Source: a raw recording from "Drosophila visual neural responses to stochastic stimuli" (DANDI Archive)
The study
The authors image neurons of the motion-detection circuit in the optic lobe of living flies during visual stimulation, and alter ion channel expression in single cell types to ask how the timing of excitatory and inhibitory inputs relates to the speed tuning of motion detection.

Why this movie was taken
It is one of many recordings, here from a female control fly with no manipulation listed; other flies in the collection carry RNAi against the calcium channel cacophony in CT1. The single grey panel shows GCaMP6f in the inhibitory amacrine cell CT1, an input to the direction-selective T4 cells; brighter means higher calcium. The clip covers 0 to 59.69 s in 195 frames, each the average of 4 raw frames (about 0.31 s per frame, using the stated 13 Hz; the file's series header says 3 Hz, taken to be an error), so faster changes are blurred. It is a short excerpt (raw frames 725-1504 of 11577). The stimulus shown and its timing are not stored, the scale and the part of the optic lobe are not given, and the picture may be rotated or mirrored. Frames appear already motion-corrected, so jumps or black margins can occur; contrast is fixed, and bleaching is uncorrected. Horizontal stripes or uniform flicker are probably stray stimulus light.

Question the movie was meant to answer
Does the calcium signal of CT1 in a control fly change over time during a visual-stimulus session, and if so, where and how?

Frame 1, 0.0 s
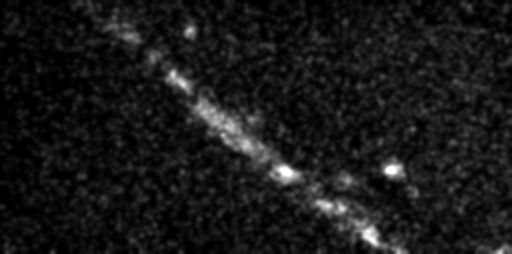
CT1 is a single giant inhibitory amacrine cell serving one optic lobe, and its GCaMP6f signal here fills a narrow oblique band that is probably one of its terminal layers seen edge-on. In other work, CT1 places about one terminal per column in medulla layer M10 and in lobula layer Lo1 (PMC6338461), and each terminal responds as a nearly independent unit, to brightening in the medulla and to darkening in the lobula (PMC7069908). CT1 is probably GABAergic and contacts the null side of T4 dendrites in M10 and of T5 dendrites in Lo1, so it is thought to help suppress non-preferred motion. The picture does not say which layer this is. Depolarisation opens voltage-gated calcium channels such as cacophony, and the calcium that enters drives transmitter release; GCaMP6f reports that calcium with some delay. The recording asks whether, where and when these terminals respond in an unmanipulated fly.

At this moment calcium is uneven along the layer: a few compact foci outshine a diffuse middle stretch, with dimmer gaps between them. The foci may be terminals with higher calcium, but thicker processes or more indicator in the optical plane would look the same. The isolated bright spots beside the band are probably CT1 neurites cut in cross-section or stray terminals. One frame cannot separate resting level from a visual response, so this serves as the reference.

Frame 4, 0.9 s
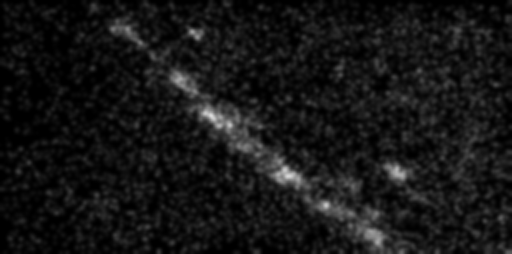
CT1's terminal layer stays near its starting level for about 0.6 s, with the same foci standing out, and then loses about a quarter of its signal within one frame, along its whole length. The brightest focus and the foci further along the layer become fainter and more smeared, and shift slightly. The larger isolated profile beside the layer had already been fading over the first 0.6 s, so it does not follow the layer exactly, but it too is smeared in the last frame.

A calcium drop could be this fast, since GCaMP6f signals decay with a half-time near 0.4 s in fly synaptic boutons (PMC4846379). A change in light over the whole visual field could also lower calcium in many terminals together. But electrically isolated terminals should keep their positions and outlines as they dim. Loss of sharpness across the cell, including the probable neurite, fits better with the brain moving briefly through the focal plane, as happens in a living fly when it moves or its muscles contract. This fall is therefore weak evidence for a response. The foci persisting in place until then suggests stable structure or steady resting calcium rather than flickering activity.

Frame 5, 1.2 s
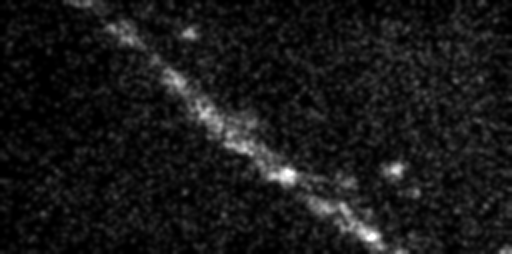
CT1's brightest focus recovers within one frame, returning as a compact spot, and the isolated profile beside the layer sharpens with it. The terminal layer also reads as a more continuous strip: the patchy middle stretch fills in, and more of the layer shows at its far end. Several parts of the cell shift slightly in the same direction, the isolated profiles included.

Dimming, blurring and displacement that largely reverse together within about 0.3 s support the earlier reading that the brain briefly moved through the focal plane. A calcium rise could brighten terminals this quickly, because GCaMP6f rises faster than it decays, but it would not move or sharpen a neurite-like profile. Some local calcium entry at the bright focus cannot be excluded. That the focus comes back at the same place in the layer suggests a lasting feature, probably a large or indicator-rich terminal or one with high resting calcium, so there is still no clear visual response.

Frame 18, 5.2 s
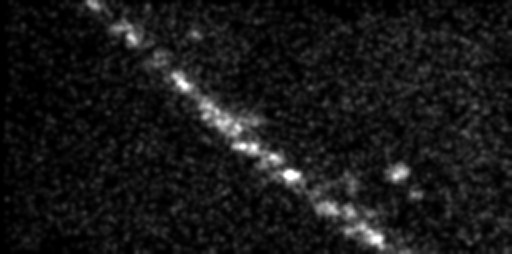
CT1's terminals gain signal together along the whole layer. After a brief low at 2.5 s, the layer climbs for about 2.4 s to a peak at 4.9 s, roughly half as bright again, and is only a little lower at 5.2 s. The upper foci, the middle stretch, the brightest focus, the beads below it and the lower end all take part. This slow, shared climb is the first candidate for a layer-wide calcium rise. GCaMP6f could follow it easily, and a gradual strengthening of excitatory input to many columns would produce it, even though the terminals are electrically isolated from one another.

The isolated profiles do not all join in: the larger one fluctuates and ends fairly bright, while the upper one fades from 4.6 s and is weakest at 5.2 s. That split argues against brighter excitation light. It could mean that terminals gain calcium and neurites do not, but also that the tissue moves slightly in depth, bringing the layer fully into the focal plane as the upper profile leaves it.

By 5.2 s the stretch leading to the brightest focus breaks into compact beads, as a row of columnar terminals would. That focus keeps its place throughout, which strengthens the view that it is a lasting terminal feature.

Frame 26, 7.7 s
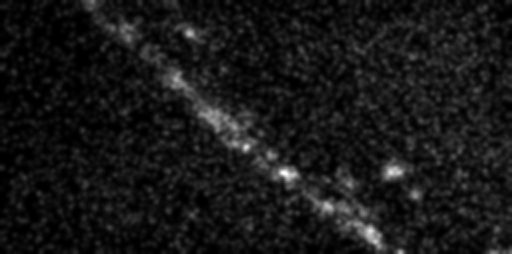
CT1's whole terminal layer loses signal over about 2.5 s, falling by more than a third from 5.2 s to 7.4-7.7 s and ending well below its resting level. The upper foci and the middle stretch fall most, but the brightest focus, the beads below it and the lower end decline too, so this is not a loss in one group of columns. The beads seen at 5.2 s have merged into a more continuous strip by 5.5 s.

The isolated profiles do not follow: the upper one is brighter than at 5.2 s, and the larger one fluctuates but ends only slightly fainter. The faint tissue background even rises by about 15% up to 7.1 s. Bleaching or dimmer excitation should have lowered all of these. Calcium may therefore be falling in the layer's terminals, perhaps as excitatory columnar input weakens and fewer calcium channels open. The decline outlasts the indicator's own decay, so calcium entry would have to wane gradually. A slow focal drift, taking the layer out of the plane and the upper profile and other tissue into it, explains this at least as well. The brightest focus is dimmest at 7.4 s and partly recovers by 7.7 s, so it remains a lasting feature.

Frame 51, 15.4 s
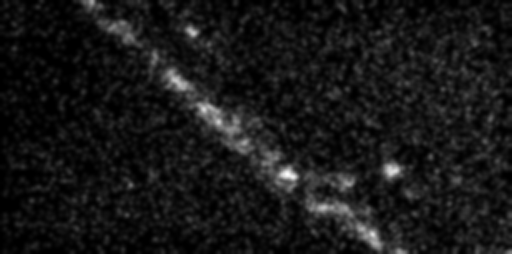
CT1's terminal layer regains its signal abruptly. It rises by about half within 0.6 s, from 7.7 to 8.3 s, along its whole length, so the preceding decline was not lasting. It then eases to slightly below rest at 10.8-11.7 s, gains again by about a fifth at 14.5-15.1 s, and drops back by 15.4 s. No level is held.

GCaMP6f can rise this fast, and terminals in many columns driven together could brighten while a neurite does not. But the larger isolated profile moves the other way in the first recovery: it is fainter at 8.0-8.9 s while the layer is a narrow, nearly continuous strip, and its small neighbour almost vanishes at 8.9 s. At 10.2 s both profiles are bright and compact while the layer looks wider and more broken, and by 15.4 s the larger one is sharp again beside a segmented, dimmer layer. This opposite behaviour, with changing outlines, suggests that slightly different depths of CT1 enter the focal plane, which makes focal drift the likelier cause of the 7.7 s low. A calcium contribution cannot be excluded.

The curved process beside the lower layer at 15.4 s is probably a neurite coming into plane. The brightest focus persists throughout, as a lasting terminal feature would.

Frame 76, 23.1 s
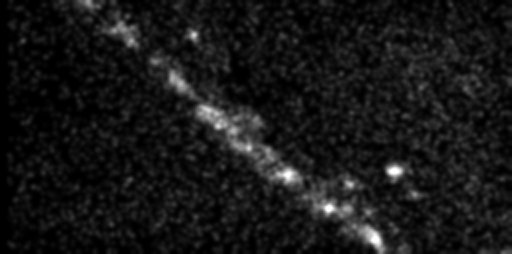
CT1's whole terminal layer dips and rebounds once in this interval. It falls to about three quarters of its resting level by 18.2 s, then rises by more than half within 0.6 s to a peak at 18.8 s, and is back near rest by 19.4 s. Upper foci, middle stretch, brightest focus and the beads below it share the dip and recovery. A synchronous pause and return of input to many columns could do this, since the rebound is fast enough for GCaMP6f. However, the larger isolated profile stays bright during the dip and fades at the peak, when its small neighbour nearly disappears. The layer and the profiles again trade places, so a brief excursion in depth is at least as likely.

From 19.4 s the layer level changes little. One terminal-like focus just below the brightest one stands out at 20.6 s, merges into a diffuse strip at 21.8 s and returns as a compact spot at 23.1 s, while the brightest focus persists. Local calcium entry in one isolated terminal could do this within a second. A small shift in depth could too: at 23.1 s the larger profile also turns bright and compact and a small spot sharpens beside the lower layer. The curved process of 15.4 s does not persist as a continuous outline; part of it was probably the lower layer itself, whose beads separate by 16.6 s.

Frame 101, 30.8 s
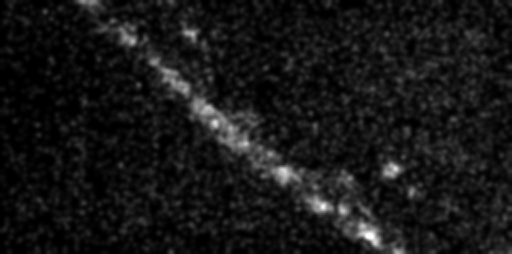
CT1's terminals again vary around a resting level, with no sustained or spreading calcium change over these eight seconds. At 24.3 s the layer is a smooth, nearly continuous strip, while the larger isolated profile fades and its small neighbour almost disappears. By 27.1 s both are back beside a more segmented layer. This repeats the pairing seen at 8.9 and 10.2 s, so recurring shifts in depth, probably from brain movement, look likelier than a calcium response.

The focus just below the brightest one is less bright and compact at 24.3-25.5 s, compact at 27.1 s and drawn out along the layer by 28.3-29.5 s. Its early dimming is partly shared with the larger profile, which weakens the case for local calcium entry. At 29.5 s, however, it is diffuse while the profile and brightest focus are compact, so local input to this terminal remains possible. The brightest focus softens at 30.8 s but stays in place, and without stimulus timing none of these changes can be tied to vision.

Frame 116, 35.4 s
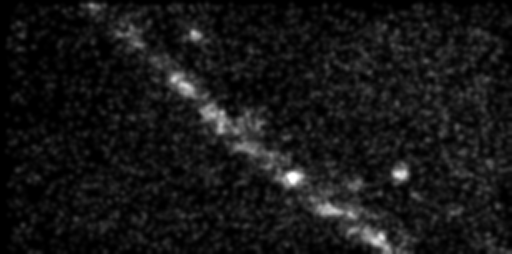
CT1's terminals still fluctuate around a resting level, with no lasting or spreading calcium change. The brightest focus, soft at 30.8 s, is compact by 31.4 s, broadens at 34.5 s and is compact again at 35.4 s. The larger isolated profile also softens at 34.5 s and sharpens at 35.4 s as the whole picture shifts, so movement probably explains this last step better than calcium entry.

The focus just below the brightest one breaks into two beads by 32.3 s and is diffuse by 34.5 s, while the focus near the layer's lower end stays bright until 34.5 s, then dims and spreads. Calcium could be waning in single terminals as their input weakens, but the changing outlines favour a different depth.

The earlier pairing of a smooth layer with a faint larger profile is not strict: at 33.2 s the layer is smooth, yet that profile stays bright while the upper one fades. Tissue tilt could do this, so a simple rise and fall in depth is not enough.

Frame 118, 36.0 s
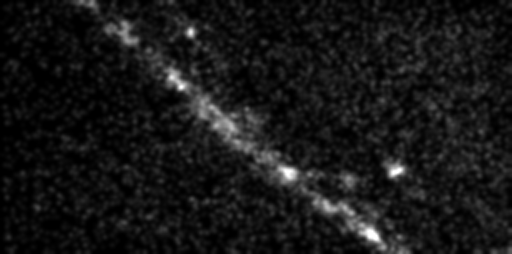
CT1's terminals show no layer-wide calcium change in this 0.6 s, but the signal is redistributed along the layer. The focus near the lower end, which had dimmed and spread by 35.4 s, is brighter and more compact by 35.7 s and stays so, so its earlier loss was brief. Over the same frames the focus just below the brightest one goes from a solid wedge to fainter separate beads, the brightest focus weakens slightly, and the middle stretch fills into a smoother strip.

Electrically isolated terminals could gain and lose calcium independently like this as their columnar inputs change. However, the layer and the isolated profiles all shift together in the same direction, and the larger profile softens at 35.7 s, then sharpens into a more elongated shape. Brain movement that exposes slightly different parts of CT1 is therefore the likelier cause. The larger profile is bright beside a smooth middle stretch, again showing that depth alone does not pair the two.

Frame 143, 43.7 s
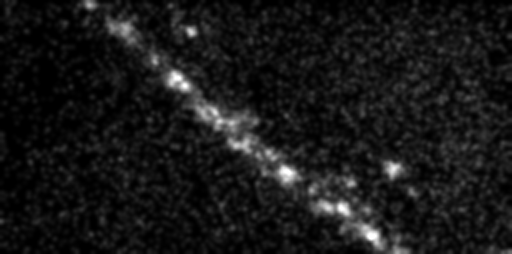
CT1's terminal layer dips twice and then stays above its resting level. It loses about a fifth of its signal at 40.0 s, recovers for one frame, dips again at 40.6-40.9 s, and is back above rest by 41.2 s. After one more short fall at 42.2 s, it holds about 15-20% above rest from 42.5 to 43.7 s. Upper foci, middle stretch, brightest focus and lower end all take part, so many columnar terminals may be gaining calcium together; the plateau is longer than the indicator's own decay.

The dips look more like movement. At 40.0 s the brightest focus, the lower-end focus and the middle stretch are faint and smeared while the larger isolated profile stays bright, which argues against weaker excitation light; but the upper profile blurs, and at 40.9 s the larger profile blurs as well. Over the plateau the profiles show no matching gain. A shared rise in input would explain that, and so would the layer sitting better in the focal plane.

The brightest focus, already weakened by 38.5 s, peaks at 42.5 s. By 43.7 s the focus just below it resolves into two compact beads, the farther one well above its usual level. Calcium entry into one isolated terminal could do this, but small spots between the layer and the larger profile sharpen too, so a change of depth remains a strong alternative.

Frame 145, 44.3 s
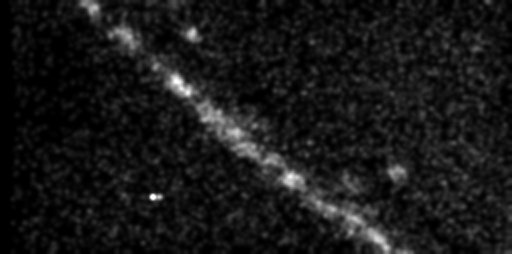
CT1's layer slips back to its resting level at 44.0 s and only its upper half brightens again by 44.3 s. The most local change is in the farther of the two beads just below the brightest focus, which loses its whole gain by 44.0 s and returns to its usual level. The nearer bead dims less, and the brightest focus and the small spot beside the layer persist. Calcium clearing from one electrically isolated terminal as its input weakens could be this quick, given GCaMP6f's decay. The fading bead also loses its outline, however, the layer dims along much of its length, and the larger isolated profile softens, so local calcium loss remains only a possibility.

By 44.3 s the lower layer is a smooth strip, the lower-end focus is smeared, the larger profile is faint and its small neighbour is gone, while the upper foci and the upper profile are bright. Tilt of the tissue would favour one end of the layer like this, so movement probably explains this second step, although stronger input to the upper columns is possible. The brightest focus stays in place, as a lasting terminal feature should. The sharp double spot that appears far from the layer in this single frame is probably a detector artefact or debris rather than a CT1 terminal switching on.

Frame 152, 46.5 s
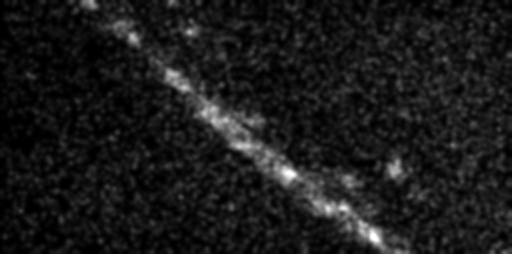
CT1's layer brightens to about a fifth above rest at 44.6-44.9 s and then returns to rest by 45.5 s. The gain is strongest in the upper terminals and nearly absent at the lower end. Stronger input to the upper columns could raise calcium there, and the fade is slow enough for GCaMP6f to follow. But the upper isolated profile brightens with these terminals while the larger profile, nearer the lower end, is at its faintest. Tissue tilted through the focal plane, bringing the upper region in and the lower region out, explains that split better.

The smearing at 44.3 s was brief: by 44.6 s the lower-end focus is compact, the brightest focus stronger, and the larger profile's small neighbour back. The double spot far from the layer is already gone, as expected of an artefact or passing debris. The lower-end focus weakens at 45.5 s and recovers by 45.8 s, while the brightest focus stays bright; one isolated terminal could lose and regain calcium this way, but the layer also shifts.

The upper profile is sharp until 45.8 s, then fades and blurs by 46.2 s. The focus above the middle stretch is still bright then, but dims by 46.5 s. This staggered loss again points to local tilt or depth change, although reduced input to the upper terminals remains possible.

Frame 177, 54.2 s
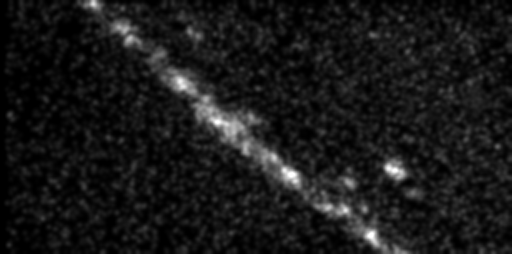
CT1's layer sinks gradually to about 15% below rest by 51.1 s and recovers, then its upper and middle terminals gain signal at 53.8-54.2 s. By 48.9 s the brightest focus is round and compact, the layer is beaded, and the focus just below the brightest one stands out. At 50.5 s the brightest focus and middle stretch are softer, and the upper profile, sharp at 47.7-48.9 s, blurs with them. Weaker input could lower terminal calcium, but this shared loss of sharpness favours a shift in depth, with the larger profile little affected.

The middle stretch becomes smooth at 52.9 s, then it and the foci above it brighten by about a quarter at 54.2 s, while the focus just below the brightest one loses about a quarter of its signal. Calcium entering a group of neighbouring columnar terminals as their input strengthens could do this, with other columns losing input. However, the larger profile brightens by about a third and becomes elongated, the upper profile weakens and the image margin shifts, so movement is the likelier cause. The brightest focus keeps its place, as before.

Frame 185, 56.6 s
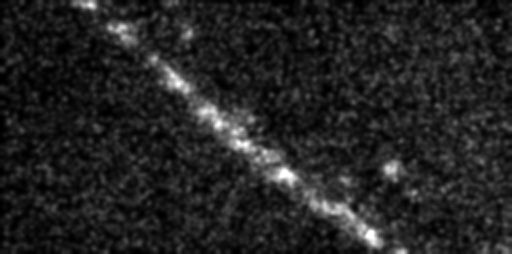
CT1's layer brightens by about a third just as stray light first floods the background, making this the best-timed candidate for a visual response so far. At 56.3 s the background rises in faint stripes over the whole picture, including areas without CT1, and by 56.6 s it is about half as bright again as at any earlier level. The stimulus display has probably just come on: recordings of two other flies in this collection show a background step at nearly the same point of the session. After allowing for the added light, the layer still rises from 56.3 to 56.6 s, from the upper terminals to the lower end, as columnar drive to many terminals would produce.

The rise is not decisive. Upper and middle terminals had lost the gain of 54.2 s within a second, and at 56.0 s the brightest focus had dropped by about a quarter and smeared, so part of the rise is probably a return to focus. The layer rebounded as steeply at 18.8 and 41.2 s without any such light. The larger isolated profile dims slightly at 56.6 s while the layer becomes a continuous strip, a pairing seen before with depth shifts. The brightest focus stays in place throughout.

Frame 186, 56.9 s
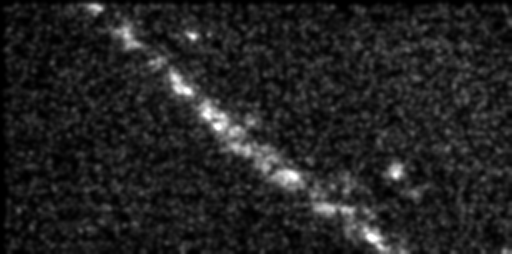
CT1's layer holds most of the rise of 56.6 s for a second frame. The upper and middle terminals and the brightest focus stay about as bright, while the terminals below that focus fade: the stretch just below it breaks into dimmer segments with a gap, and the lower end returns to rest. The stray light keeps its new level, so the display is probably still on. A luminance step that drives many columns, followed by GCaMP6f's decay over a few hundred milliseconds, could keep most terminals bright for this long. In other work CT1 responds to brightening in the medulla and darkening in the lobula (PMC7069908), so a rise to a display coming on would fit M10 terminals, but the layer is not identified here.

Movement still takes part. The layer and isolated profiles shift together and a margin opens at the image edge, while the upper profile tightens into a compact spot. The middle stretch resolves into separate beads, as expected if its columnar terminals came into sharper focus, and the loss below the brightest focus may be the same tilt. The brightest focus keeps its place but broadens along the layer, so it again looks like a lasting terminal feature.

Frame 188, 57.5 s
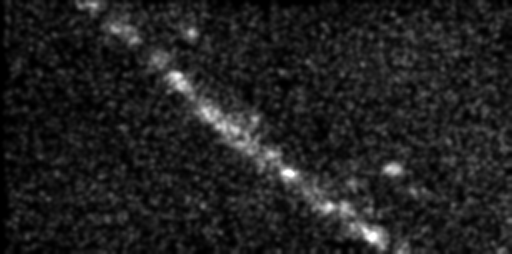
CT1's layer loses more than half of the rise of 56.6-56.9 s within 0.3 s and then holds slightly above rest, while the stray light from the display stays near its new level. A transient that decays under a steady light is what CT1 would be expected to give if the display drove it, because CT1 behaves as a band-pass filter in other work, with a peak that returns toward baseline (PMC7069908). The pace is quick but possible for GCaMP6f. By 57.2 s the separate beads of the middle stretch have merged into a duller, more diffuse strip, and the uppermost foci have faded.

The decline is not uniform, however. The focus above the middle stretch dims at 57.2 s but partly recovers by 57.5 s, while the lower-end focus first weakens and then becomes bright and broader. The upper profile softens by 57.5 s, and the larger one is bright at 57.2 s, then flattened. Movement through a tilted focal plane therefore still competes with a visually driven transient, and one event cannot separate them.

The brightest focus tightens from a broad patch to a compact spot in the same place, so its broadening at 56.9 s was not calcium spreading to neighbouring terminals.

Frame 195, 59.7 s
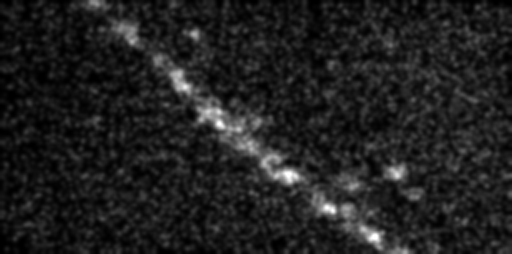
CT1's terminals end the clip only about 5% above their earlier resting level, although the stray light shows that the display is probably still on. If the rise at 56.6 s was a response to the display, it was therefore brief, as expected for a cell that signals change more than steady light. The layer as a whole stays almost flat over these two seconds.

The remaining changes are local and brief. Just below the brightest focus, two neighbouring beads are dim at 58.2 s, the nearer brightens at 58.5 s, the farther is the more compact at 59.4 s, and the nearer is the brighter at 59.7 s. The lower-end focus dims and spreads at 58.2 s and is compact again by 59.1 s. Electrically isolated terminals following separate columnar inputs could alternate like this, but swings of this size in so small a spot are only a little larger than the photon noise expected there. The larger and upper profiles also blur together at 58.5 s and later sharpen, so movement competes with calcium entry too.

The brightest focus persists to the end, as a lasting terminal feature should. The excerpt shows no sustained CT1 response to the display, but it ends about 3 s after the light appears and cannot show how CT1 answers the stimuli that follow.

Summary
CT1 is one giant inhibitory amacrine cell whose terminals, as other work shows, sit in nearly every column of M10 and Lo1 and respond almost independently (PMC6338461, PMC7069908). Depolarisation opens calcium channels, and the calcium drives GABA release onto T4 dendrites in M10 and T5 dendrites in Lo1. GCaMP6f here marks a thin layer, probably of such terminals seen edge-on, with a few isolated profiles that may be neurites; which layer it is remains unknown.

For the first 56 s no stray light is seen, so the display was probably dark, and the signal fluctuated around a stable level without bleaching. The whole layer dipped by about a quarter at 0.9 s, climbed to 30% above rest at 4.9 s, sank to a quarter below at 7.4-7.7 s and recovered by 8.3 s. It gained again at 14.5-15.1 s, dipped at 18.2 s and rebounded at 18.8 s, dipped at 40.0 and 40.9 s, and ran about 15-20% high for much of 42.5-44.9 s. Isolated profiles mostly failed to follow or moved the other way, and outlines changed, so brain movement in depth is the likelier cause of most swings. At 56.3 s the background stepped up by about half and stayed up. The layer rose from about rest to 30% above it at 56.6-56.9 s, then settled about 5% above rest. The brightest focus kept its place throughout.

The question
CT1's GCaMP6f signal does change, mostly as shared swings of the whole layer lasting from a fraction of a second to a few seconds; the answer on vision is partial. Stimulus times are not stored, but the lasting background step at 56.3 s, also found near the same session point in two other flies of the collection, probably marks the display coming on. The brief layer-wide rise that follows within 0.3 s is the best candidate for a visual response. It is not proven: it starts from a defocused low at 56.0 s, and rises as steep occurred at 18.8 and 41.2 s without the light. Swings before 56.3 s are more likely movement or spontaneous calcium than responses to the display. Only about 3 s with the light are shown, averaging blurs fast signals, and one control excerpt cannot test the role of cacophony.

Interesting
First, the rise at 56.6-56.9 s decays while the light stays on. In other work CT1 is band-pass and responds to brightening in the medulla but to darkening in the lobula (PMC7069908), so a transient rise to a display coming on would fit M10. Confidence is low to moderate, from one event. Repeated light steps with a calcium-insensitive red marker would test it.

Second, the slow climb to 4.9 s and fall to 7.7 s involve all parts of the layer before any stray light. They could be shared spontaneous calcium across isolated terminals, or the layer drifting through focus. The upper profile moves oppositely and the tissue background rises as the layer falls, which favours drift. Volumetric imaging would separate these.

Third, the brightest focus persists from 0.0 to 59.7 s. It could be a terminal with high resting calcium and perhaps tonic GABA release, or simply one with more indicator or volume in the plane. The persistence is clear, its cause is not.

Fourth, neighbouring beads below that focus vary unequally. Most of these swings are little larger than photon noise; the gain in the farther bead at 43.7 s is the clearest exception. Confidence in independent calcium entry is low. Small flashed stimuli would show whether each bead has its own receptive field.

